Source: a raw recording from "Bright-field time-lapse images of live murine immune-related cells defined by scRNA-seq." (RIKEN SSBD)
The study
The depositors filmed single live mouse cells in bright field, then isolated each with an automated cell picker and profiled it by single-cell RNA sequencing, which gave its type. One set covers three cell lines (T cell, leukemia, hematopoietic progenitor); the other covers primary peripheral blood mononuclear cells (CD4+ T, CD8+ T and B cells).

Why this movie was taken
It is one of many recordings that pair a cell's appearance over time with its sequenced type. This one is a primary CD8+ T cell. Greyscale transmitted light, Nikon Ti2-E inverted microscope, 20x objective, one focal plane; there is no fluorescent reporter, and brightness depends on optical contrast and focus. 30 frames, 1 min apart, 0 to 29 min. The field is 32 x 32 µm, enlarged 4x (bicubic) to 0.08 µm per pixel, with fixed contrast and no frames dropped or averaged. The crop appears to be re-centred on the cell in each frame (inferred), so travel across the dish cannot be read, and neighbours or debris may shift. Any other cell in view is of unknown type. No treatment, stimulus or control is recorded; medium, temperature and substrate are unknown.

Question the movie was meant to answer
What do the shape, outline and internal texture of this cell look like from minute to minute, and do they change over the recording?

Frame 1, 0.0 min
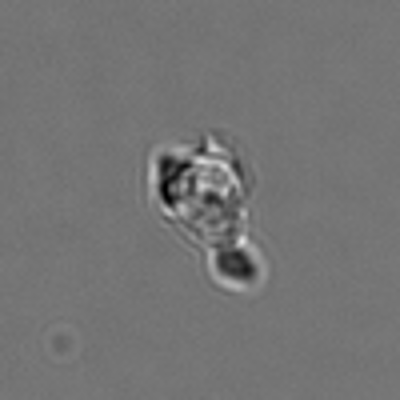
This primary mouse CD8+ T cell is the cytotoxic lymphocyte that patrols blood and tissue for peptide on MHC class I. Most of a resting T cell is nucleus, wrapped in a thin rim of cytoplasm and a contractile actin-myosin cortex beneath the membrane. In other work, circulating T cells are nearly round, and they polarise when chemokine, adhesion or activation signals bias that cortex: actin polymerisation pushes out a front while myosin II squeezes the rear into a uropod. Local loss of membrane-cortex attachment instead lets pressure inflate a bleb. The recording asks how stable such a shape is from minute to minute, in a cell later typed by its RNA.

The cell is already far from round, so its cortex is not under uniform tension. Its granular body, probably mostly nucleus with crowded organelles, is about 7 µm across, and the whole cell spans roughly 12 µm. At one end a smooth, texture-poor knob joins the body at a narrow neck, suggesting cytoplasm largely free of organelles; an angular, similarly smooth lobe lies at the opposite side, with a small pointed projection nearby. The knob could be a uropod, a leading pseudopod, a bleb or an attached fragment. One frame cannot separate these or show migration; its persistence or retraction will help.

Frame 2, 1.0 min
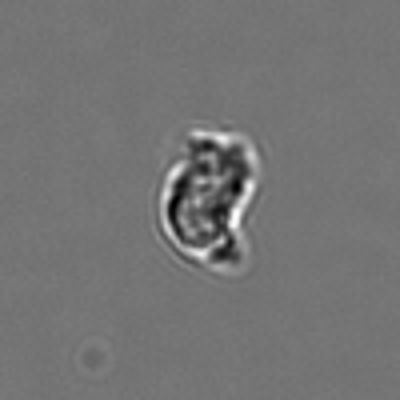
The T cell has remodelled its whole outline within a minute, so its cortex is being actively reorganised, not holding a fixed distorted shape. The knob has probably shrunk and been drawn back toward the body: a smaller, irregular lobe now sits at the same end, without the long neck. That makes an unrelated attached fragment less likely, and fits myosin II contracting the cortex and pushing cytoplasm back, as in a retracting bleb or pseudopod or a shortening uropod.

The angular lobe has gone, leaving a smooth convex flank, while the opposite flank has become concave and the end away from the knob carries a broader, blunt lobe. Actin-driven protrusion there, with contraction along the concave side, would produce this bean shape. Relative to a small particle lying nearby, the convex flank advanced about 2 µm and the concave flank drew in about 3 µm. The cell has therefore probably begun to crawl with its convex side leading, although one step cannot fix front and rear. The cell may also have rolled or shifted in focus, which could explain some of the lobe changes and the altered internal texture.

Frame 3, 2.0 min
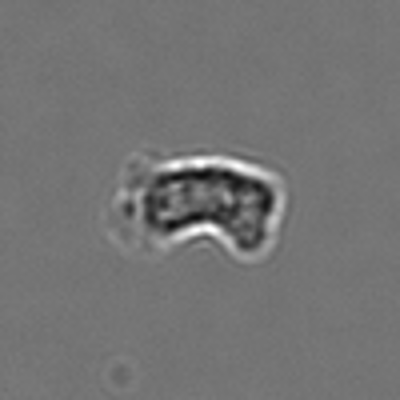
The T cell has elongated into a bent, clearly polarised shape, so its two ends now differ in what they contain. The textured body is narrower, about 5 µm across and 11 µm long, with one flank concave; cortical contraction probably squeezes it, and a compliant nucleus may be bending with it. One end carries a new, faint fan-shaped fringe holding a single dark granule. Its low contrast suggests a thin sheet largely free of organelles, as expected of an actin-rich lamellipodium, though shallow blebs or an out-of-focus lobe could look similar. The other end is a thick, rounded, bent lobe, a candidate rear.

Relative to the nearby particle, the end bearing the fringe advanced about 5 µm while the opposite end hardly moved, carrying the cell's centre nearly 3 µm toward the fringe. The particle keeps its place against the faint background of the field, so this is unlikely to be its drift. It is what the protrusion half of a crawling step looks like, and it continues the previous minute's direction, supporting the fringe as the front. The long axis has turned by nearly a right angle, so whole-cell rotation could account for part of the change, and matching these ends to the earlier knob and lobe is uncertain.

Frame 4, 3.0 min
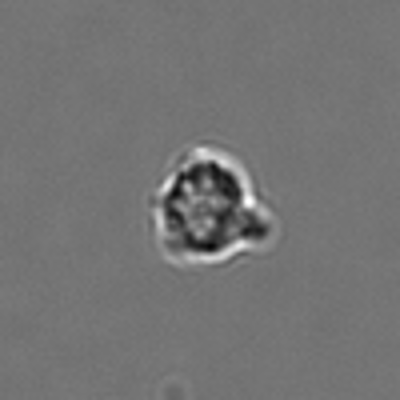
The T cell has pulled itself back together: the bent, 11 µm body is now a compact one about 7 µm across, with a short knob on the side opposite the former fringe. This looks like the contraction half of a crawling step, with myosin II probably drawing in the rear and the nucleus recoiling to a rounder shape. Relative to the nearby particle, the trailing edge advanced about 5 µm, while the body moved nearly 4 µm into the space the fringe had occupied and the outer limit of that end gained only about 1 µm.

This third shift in the same direction, about 10 µm in three minutes, strengthens the reading of the fringe as the front and shows that the cell has held one heading so far. The knob is therefore a good uropod candidate, its dark contents possibly organelles gathered at the rear. The fringe is largely gone, leaving only a low, smooth margin, so the front was probably retracted or filled by the body. The cell tilting up on end could still mimic part of the rounding.

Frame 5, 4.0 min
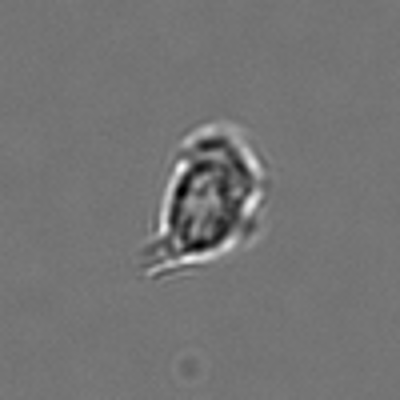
The T cell has polarised again, probably starting another protrusion phase after the contraction at 3 min. A low-contrast, faintly streaked extension about 3 µm long now projects roughly from the side of the former fringe, and the whole cell spans about 13 µm. Relative to the particle, the body moved about 2 µm toward it, broadly the extension's side, so the heading has turned sharply from the run of the first three minutes. The extension's end advanced about 4 µm while the margin opposite gained less than 1 µm. Outgrowth ahead of a nearly stationary rear favours a thin actin-driven front over a tail dragged behind, although focus could mislead.

The knob has mostly been drawn in, leaving a faint dark remnant on the flank, so this uropod candidate was short-lived or merged into a broader rear. The textured body, probably the nucleus and nearby organelles, is now oval, and a smoother angular cap of cytoplasm separates it from the trailing margin. A forward-positioned nucleus is typical of amoeboid leukocytes in other work (PMC12307229), but a tilted cell could look similar.

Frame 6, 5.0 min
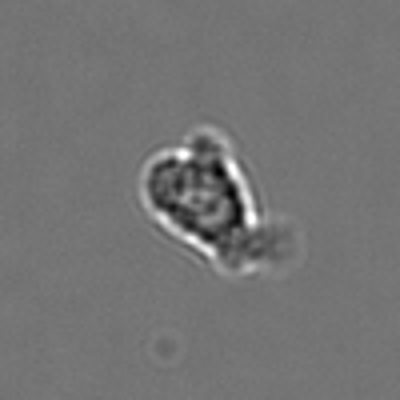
The T cell has abandoned its short-lived streaked extension and protruded from a different flank, so its polarity is being reset, not held by one stable front. A faint fan, about 4 µm long with a few dark granules, now projects roughly a quarter turn from the old extension, which has disappeared. Actin assembly has probably shifted to a new site while contraction drew the old one in. At 2 min a similar fan appeared, but a bleb, an out-of-focus lobe or whole-cell rotation remains possible.

Relative to the particle, the cell moved nearly 3 µm toward the fan, favouring this as the new front. That heading runs roughly back along the route of the first three minutes, so the early run has been reversed. It also weakens the 4 min reading of the streaked extension as a lasting front. The body now tapers toward the fan, and its broad end is rounded. The angular cytoplasmic cap has narrowed to a small dark-centred knob, probably pinched by contraction and a candidate uropod, although a small bleb would look alike.

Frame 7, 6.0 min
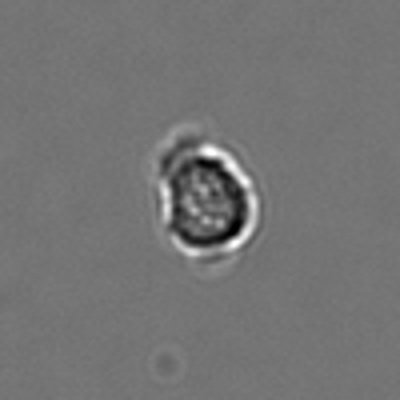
The T cell has drawn its fan in and rounded up, so that protrusion did not become a lasting front. Within a minute, the tapered body has become a compact oval about 6 by 7.5 µm. A continuous dark margin and a more even granular interior fit cortical tension becoming more uniform and the nucleus recoiling, although a focus change could produce some of this. Only a faint, thin crescent remains at the end nearest the particle, perhaps residual cytoplasm from the fan or a new small ruffle.

On the side opposite this crescent, the dark-centred knob has given way to a broader, low-contrast cap hugging the body. It may be the knob spreading sideways or a new protrusion beside it, so its role as a uropod is doubtful. If the particle is stationary, the body moved about 1.3 µm away from it, broadly toward the cap rather than into the fan. This weakens the 5 min reading of the fan as the new front, though cell rolling remains possible.

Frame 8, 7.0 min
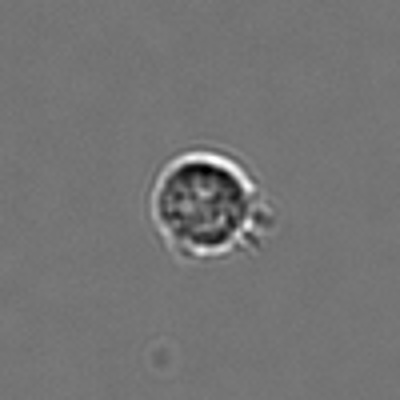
The T cell has drawn in its cap and become almost circular, so the cap seen at 6 min did not become a lasting front. The textured body is now about 7 µm across in every direction, and most of its outline is a smooth arc, as expected when cortical tension evens out and the nucleus recoils. If the particle is stationary, the body moved less than 1 µm, slightly back toward it, so this looks more like a pause than a crawling step.

Rounding is incomplete. Two narrow, dark-cored stubs about 2 µm long now project side by side from the flank roughly opposite the former cap. They could be actin-rich ruffle folds starting a new front, a pair of blebs, or wrinkled membrane at a rear; none persisted from the previous minute in this place. A low wedge of cytoplasm remains on the particle-facing side. The coarser internal mottling may reflect rearranged organelles and nucleus, but rotation or focus could produce it too.

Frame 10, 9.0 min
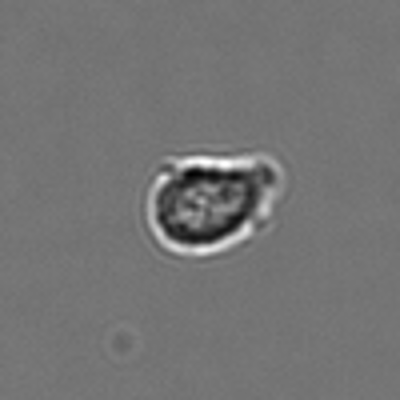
The T cell has made another crawling step, and the side that carried the two stubs now looks like its front. Most of the travel came in the first minute: the still-round body moved about 3 µm toward that side, its rear and leading margins advancing almost together, while the stubs gave way to a faint fan about 3 µm long with a dark core. In the second minute the body gained less than 1 µm and lengthened to about 8 by 6 µm, partly filling the space the fan had occupied. Actin-rich protrusion and rear contraction must therefore have followed each other within a minute if this was crawling. The direction of travel weakens the 7 min wrinkled-rear alternative.

The front is not one stable sheet: a dark-cored knob now sits at one corner of the leading end, with a fainter stub at the other. Either could be a ruffle fold, bleb or fan remnant. The flattened flank suggests local cortical tension, while the tiny stub at the trailing side is too small to call a uropod. A round body moving without elongating could also have rolled.

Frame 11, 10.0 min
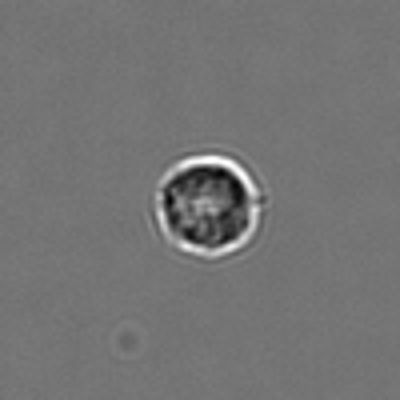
The T cell has cancelled the protrusion phase begun after 7 min and rounded up more completely than at any earlier time point. The 8 by 6 µm body is now nearly circular, just under 7 µm across, with the flattened flank bowed outward. This fits cortical tension evening out and the nucleus recoiling.

The way it rounded matters: if the particle is stationary, the rear margin hardly moved, while the textured body's leading margin drew back more than 1 µm. The cell therefore pulled in its front instead of bringing up its rear to finish a crawling step, which suggests weak or lost adhesion there. The 9 min front was real at most for a couple of minutes.

The corner knob and trailing stub have gone. Only a dark speck about 1 µm wide persists on the former leading side, possibly a fold or retraction remnant. The interior mottling is patchier, probably from rearranged nucleus and organelles, but rolling or an end-on view could also give this outline and texture.

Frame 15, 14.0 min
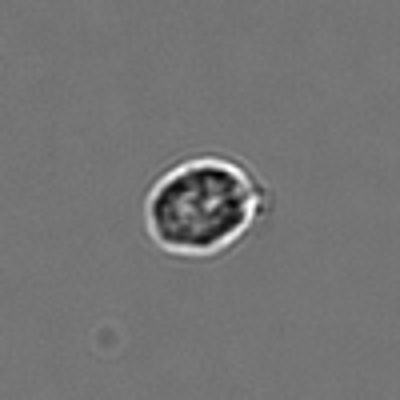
The T cell keeps probing without committing to a front: it ran through another round of protrusion and retraction but hardly travelled. After rounding up it became a smooth oval at 11 min and lost the dark speck. By 12 min a ragged cluster of lobes, reaching about 2 µm, had burst from the particle-facing end; a minute later it was almost gone and the body was nearly round. In mouse cytotoxic T cells, blebs expand in about 20 s and retract in about 30 s, but they were seen only after Arp3 was depleted, control cells making lamellipodia instead (PMC7028084). A bleb cluster fits the timing, but actin ruffle folds are at least as plausible and would look alike at this frame rate.

Now the body is oval again, about 7.5 by 6 µm, with two tiny dark-cored stubs at the end roughly opposite those lobes, on the side of the 10 min speck. The cortex may be predisposed to protrude there, although rolling could mislead. If the particle is stationary, net movement is only about 1 µm in four minutes, broadly toward the stubs. Vigorous remodelling with so little progress suggests weak grip on the substrate or unstable polarity.

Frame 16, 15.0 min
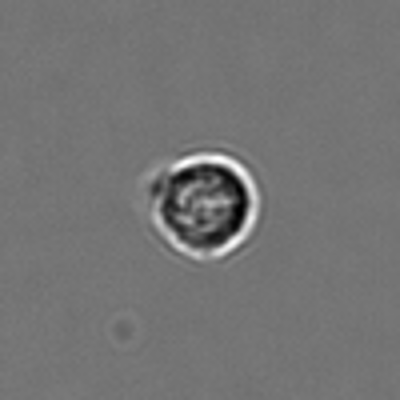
The T cell has drawn in the two stubs and started protruding from nearly the opposite side, so its polarity flipped within a minute. The oval body is now almost circular, just under 7 µm across, with a smooth margin where the stubs were; cortical tension has probably evened out again while the nucleus recoiled. A faint, low-contrast fringe about 2 µm deep with a dark core has appeared across the cell. It resembles the dark-cored fan that accompanied the step between 7 and 8 min, so a small actin-rich sheet or ruffle is likely, although a bleb could look alike.

If the particle is stationary, the body moved about 1.3 µm toward the fringe, the former stub side drawing in as the opposite margin advanced. That roughly cancels the progress of the previous four minutes. The 14 min suggestion that the stub side is predisposed to protrude is therefore weakened, though the cell may have rolled, carrying a protrusion around with it.

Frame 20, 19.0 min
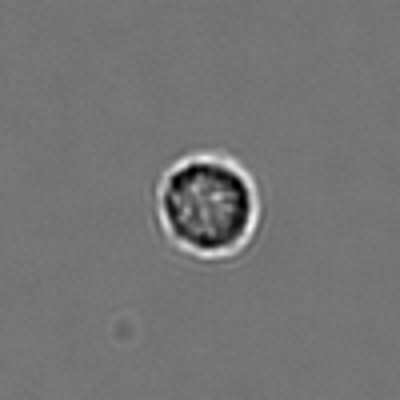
The T cell has stopped travelling but not remodelling: it makes and withdraws brief protrusions at changing sites, then rounds up. At 16 min a dark-cored fan about 3–4 µm long stood roughly 65° around the margin from the 15 min fringe, and by 17 min it was gone. A faint crescent then appeared nearly opposite, followed at 18 min by a small lobe on the particle-facing flank. Now no protrusion is visible, and the body is nearly circular, just under 7 µm across.

Throughout, the cell stayed within about 1 µm of its place relative to the particle, ending only about 0.5 µm from where it was, so the 15 min fringe did not start a step like that at 8 min. Probably, brief actin bursts or blebs push out the membrane and cortical contraction cancels them, without enough adhesion or sustained polarity to pull the body along. The shifting mottling suggests the interior is also rearranging. Alternatively, the cell may be spinning in place, carrying one changing protrusion around.

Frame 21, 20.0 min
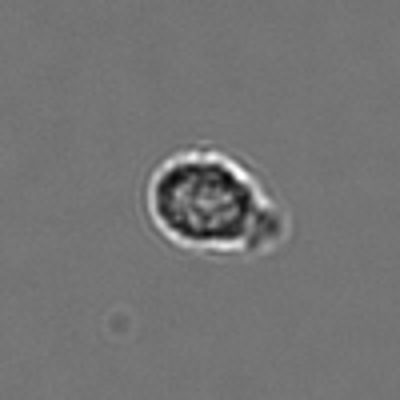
The T cell has left its round pause and polarised again, extending a new protrusion before its body travels. The circular body has become an oval about 7.5 by 6 µm, and a low-contrast lobe nearly 3 µm long now projects from one end, roughly a quarter turn from the particle-facing side. The lobe holds two or three dark spots, which may be ruffle folds or small granules in a thin, actin-rich front; a cluster of blebs could look similar. One flank runs almost straight into the lobe, as if membrane and cortex there were stretched taut.

If the particle is stationary, the body centre moved only about 0.5 µm and the rear margin did not advance. The body lengthened and narrowed mostly in place, so cortical contraction along its sides may be helping drive material toward the lobe. In the 8 min step the round body travelled as its fan appeared; here the rear stays behind, and earlier fans often failed, so this is only a candidate front. Rolling could have brought the lobe into profile, but would not readily explain its appearance from a smooth outline.

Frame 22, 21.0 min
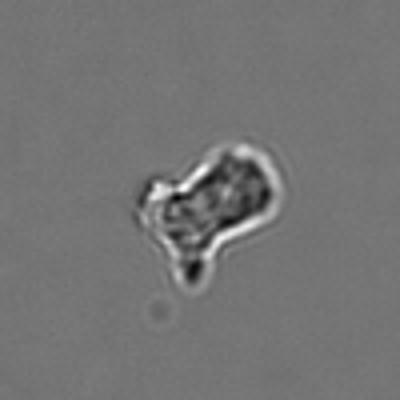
The T cell has made one of its largest shape changes in a single minute, abandoning the candidate front and repolarising the other way. The 20 min lobe is gone from that end, now smooth and rounded. The far end, until now a smooth rear, carries a thin, crinkled fringe that resembles an actin-rich ruffle. Relative to the particle, the body moved nearly 3 µm toward the fringe and that margin advanced over 4 µm, while the former lobe end drew back more than 3 µm.

The oval body has become a club nearly 10 µm long and 5 µm wide, its straight to slightly concave sides suggesting that cortical contraction squeezes a compliant nucleus and organelles along it. Beside the ruffling end, a smooth, dark-cored knob about 3 µm long projects toward the particle through a narrow neck. This could be a competing pseudopod, a bleb or a uropod, although its place near the apparent front argues against a uropod. Alternatively, the old lobe condensed into the knob as the cell turned.

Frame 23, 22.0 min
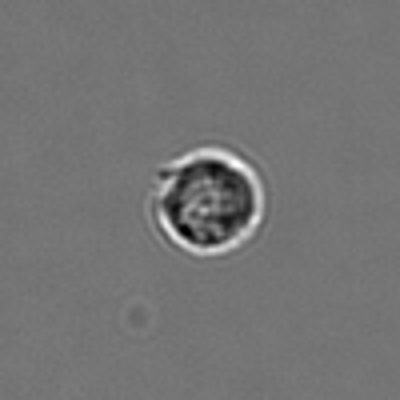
The T cell has cancelled its 21 min repolarisation, pulling in both the ruffling end and the knob and rounding from a club nearly 10 µm long to a near-circle just under 7 µm across. As at 10 min, the front gave way instead of the rear catching up: relative to the particle, the far margin hardly moved, while the textured body's ruffle-side margin drew back about 2 µm and the knob's tip about 4 µm. The ruffling end was therefore probably weakly attached, letting cortical tension pull it in as the compliant nucleus recoiled.

The 21 min fringe was thus a transient protrusion, not a lasting front. The knob's loss favours a short-lived pseudopod or bleb over a stable uropod, and a dark spot just inside the margin near its former side may be its reabsorbed contents. One narrow stub about 1 µm long remains on the former ruffle side, probably a retraction remnant or a new fold. The cell tilting on end could exaggerate the rounding.

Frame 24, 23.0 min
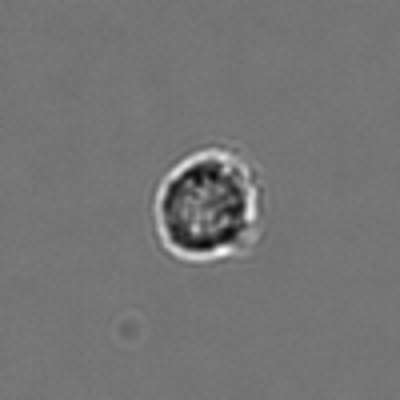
The T cell has finished drawing in the old ruffling side and begun protruding from the opposite flank, so the site of protrusion has flipped again while the body stays compact. The narrow stub is gone and its flank is smooth, which favours a retraction remnant over the start of a new fold. Across the cell, two small low-contrast lobes, each about 1–1.5 µm deep and some 5 µm apart, flank a nearly straight stretch of margin.

The cortex between them is probably still taut while membrane pushes out on either side. Smooth, texture-poor contents suit small blebs, but thin actin-rich ruffles seen partly edge-on would look alike. If the particle is stationary, the body moved about 0.9 µm away from it, broadly toward the upper lobe only, so neither is yet a convincing front. The dark spot near the former knob side has dispersed or moved out of focus, leaving its origin unresolved; rolling could explain this and some of the flip.

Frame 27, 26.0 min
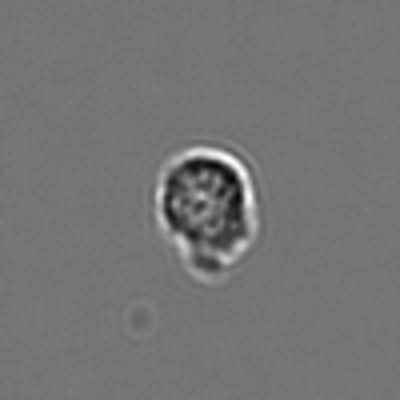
The T cell has repeated its probe-and-cancel cycle, with protrusion switching almost to the opposite side. By 24 min the upper of the two lobes had grown into a ragged, dark-spotted extension about 2–3 µm long, while the lower lobe had gone. The body narrowed to an oval without moving measurably. A minute later the extension had been drawn in and the body was round again, leaving only a tiny stub on one flank. If the particle is stationary, the cell backed away about 1 µm, so the extension probably gripped weakly.

A faint bulge on the roughly particle-facing side then became a smooth, dark-cored knob about 3 µm across, behind a shallow neck. The rear margin has not followed, so this is not yet a crawling step. Its smooth, rounded outline suits cytoplasm pushed into a bleb or blunt pseudopod by cortical contraction; its sudden appearance argues against a stable uropod. The interior spots are more distinct, but refocusing or rolling could explain this.

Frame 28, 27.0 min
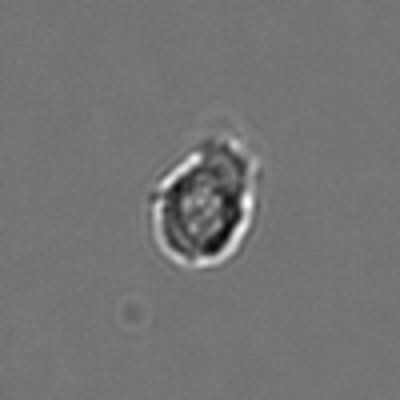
The T cell has lost the 26 min knob and begun protruding from the opposite end, so polarity has flipped again. The particle-facing end is now a smooth, broad arc. Relative to the particle, the knob's outer limit drew back by less than 0.5 µm while the near edge of the textured body advanced about 0.6 µm toward it, so the knob was probably absorbed as much by the body filling it as by retraction. That suits a blunt pseudopod or a healed bleb that the body flowed into, and its loss again argues against a stable uropod.

The body now tapers to a smoother, texture-poor cap opposite, with a very faint fringe reaching about 2 µm beyond. This is probably cytoplasm and a thin actin-rich sheet, though an out-of-focus lobe would look similar. The straightened flank beside the cap suggests taut cortex, and a tiny stub sits at its far corner. Curved internal lines now surround a granular oval, possibly the nuclear edge, but refocusing or rolling could reveal them. With the body shifting away from the fringe, no crawling step toward it is evident.

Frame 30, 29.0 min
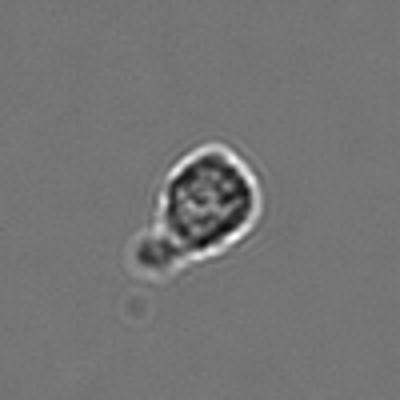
The T cell has flipped its protruding side once more and ends the recording strongly asymmetric. By 28 min it had withdrawn the cap and faint fringe and rounded up, while a tiny low-contrast lobe appeared at its particle-facing corner. Within the next minute, a dark-cored knob with a pale rim grew there, about 4 µm long, making the whole cell roughly 12 µm long. Cytoplasm has probably been pushed through a narrow neck, with actin perhaps spreading a thin sheet around it.

Relative to the particle, the body moved about 1 µm toward that side by 28 min as the old cap was drawn in. It then shifted by less than 1 µm while the knob grew, and the margin directly opposite stayed where it was. The knob therefore looks more like new outgrowth, a pseudopod or bleb, than a rear left behind by an advancing front, but the movie ends before its persistence can be tested.

Over 29 min, this cell's shape and internal texture changed almost every minute, without a lasting front or rear; rolling and focus may contribute.

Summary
This CD8+ T cell repeatedly pushes out its edge and pulls it back. After one short run it does not settle on a lasting front and rear. Actin-driven sheets or pressure-driven blebs probably make the protrusions. Myosin II contraction of the cortex probably withdraws them, while the compliant nucleus deforms and recoils.

In the first 3 min the cell held one heading and covered about 10 µm relative to a nearby particle: the fringed end advanced about 5 µm with the rear still (2 min), then the rear came up about 5 µm (3 min). It turned at 4 min and came back at 5 min, making a path of about 14 µm but a net shift of only 8 µm. A step of about 3 µm between 7 and 8 min was followed by front retraction at 10 min. From 9 to 20 min the cell stayed within about 2 µm of one place while making brief protrusions. It stretched to a 10 µm club at 21 min, rounded by 22 min, and made knobs at 26 and 29 min. Net displacement over the recording was about 7 µm. The particle kept its place against the faint fixed background to within about 0.6 µm, so particle drift does not explain the travel; rolling could contribute.

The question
The movie clearly shows that the outline changes almost every minute. The cell alternates between a near-circle just under 7 µm across (10, 15, 19 and 22 min) and polarised forms: bent at 2 min, tapered with a fan at 5 min, club-shaped at 21 min and knobbed at 0 and 29 min. A smoother oval with tiny stubs appears at 14 min.

The internal answer is only partial. The granular body changes its mottling throughout, and some protrusions hold dark cores, but one focal plane cannot separate organelle or nuclear rearrangement from rolling or refocusing; matching the mottling between minutes gives no reliable rotation. Two other CD8+ T cells recorded the same way were near-round in only 3–4 of 30 frames, against 13 here, and for many minutes kept a knob or smooth cap at one end with ruffles at the other. Unstable polarity is therefore not shared by every CD8+ T cell in the set, but so few cells cannot show what is typical.

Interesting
1. Protrusion often jumps to nearly the opposite side (15, 21, 23, 27 and 29 min). Competing actin sites or an oscillating polarity system could explain this; whole-cell rolling is the main alternative. In other work, T cells with disrupted microtubules, or previously triggered through the T cell receptor, lose a stable front or uropod (PMC2808253, PMC2928276), but nothing here reports either state. Confidence: moderate for the jumps, low for the cause. Test: image F-actin and a nuclear or centrosome marker in 3D every few seconds.

2. Fronts often collapse while the rear stays put (10 and 22 min), and the cell returns to a similar round shape. Cortical tension may overcome weak adhesion. Confidence: moderate for the collapse, low for the cause. Test: compare ICAM-1-coated with non-adhesive surfaces, and mildly inhibit myosin II.

3. Dark-cored knobs recur at different sites (0, 3, 21, 26 and 29 min), and those followed afterwards shrank or were lost within a minute or so. They could be blebs or blunt pseudopods more readily than stable uropods. Blebs in mouse cytotoxic T cells last under a minute and appeared only after Arp3 depletion (PMC7028084), so pseudopods deserve equal weight. Confidence: low. Test: image membrane, actin and myosin together; early blebs should lack cortical actin, whereas pseudopods should contain it and uropods should be myosin-rich.

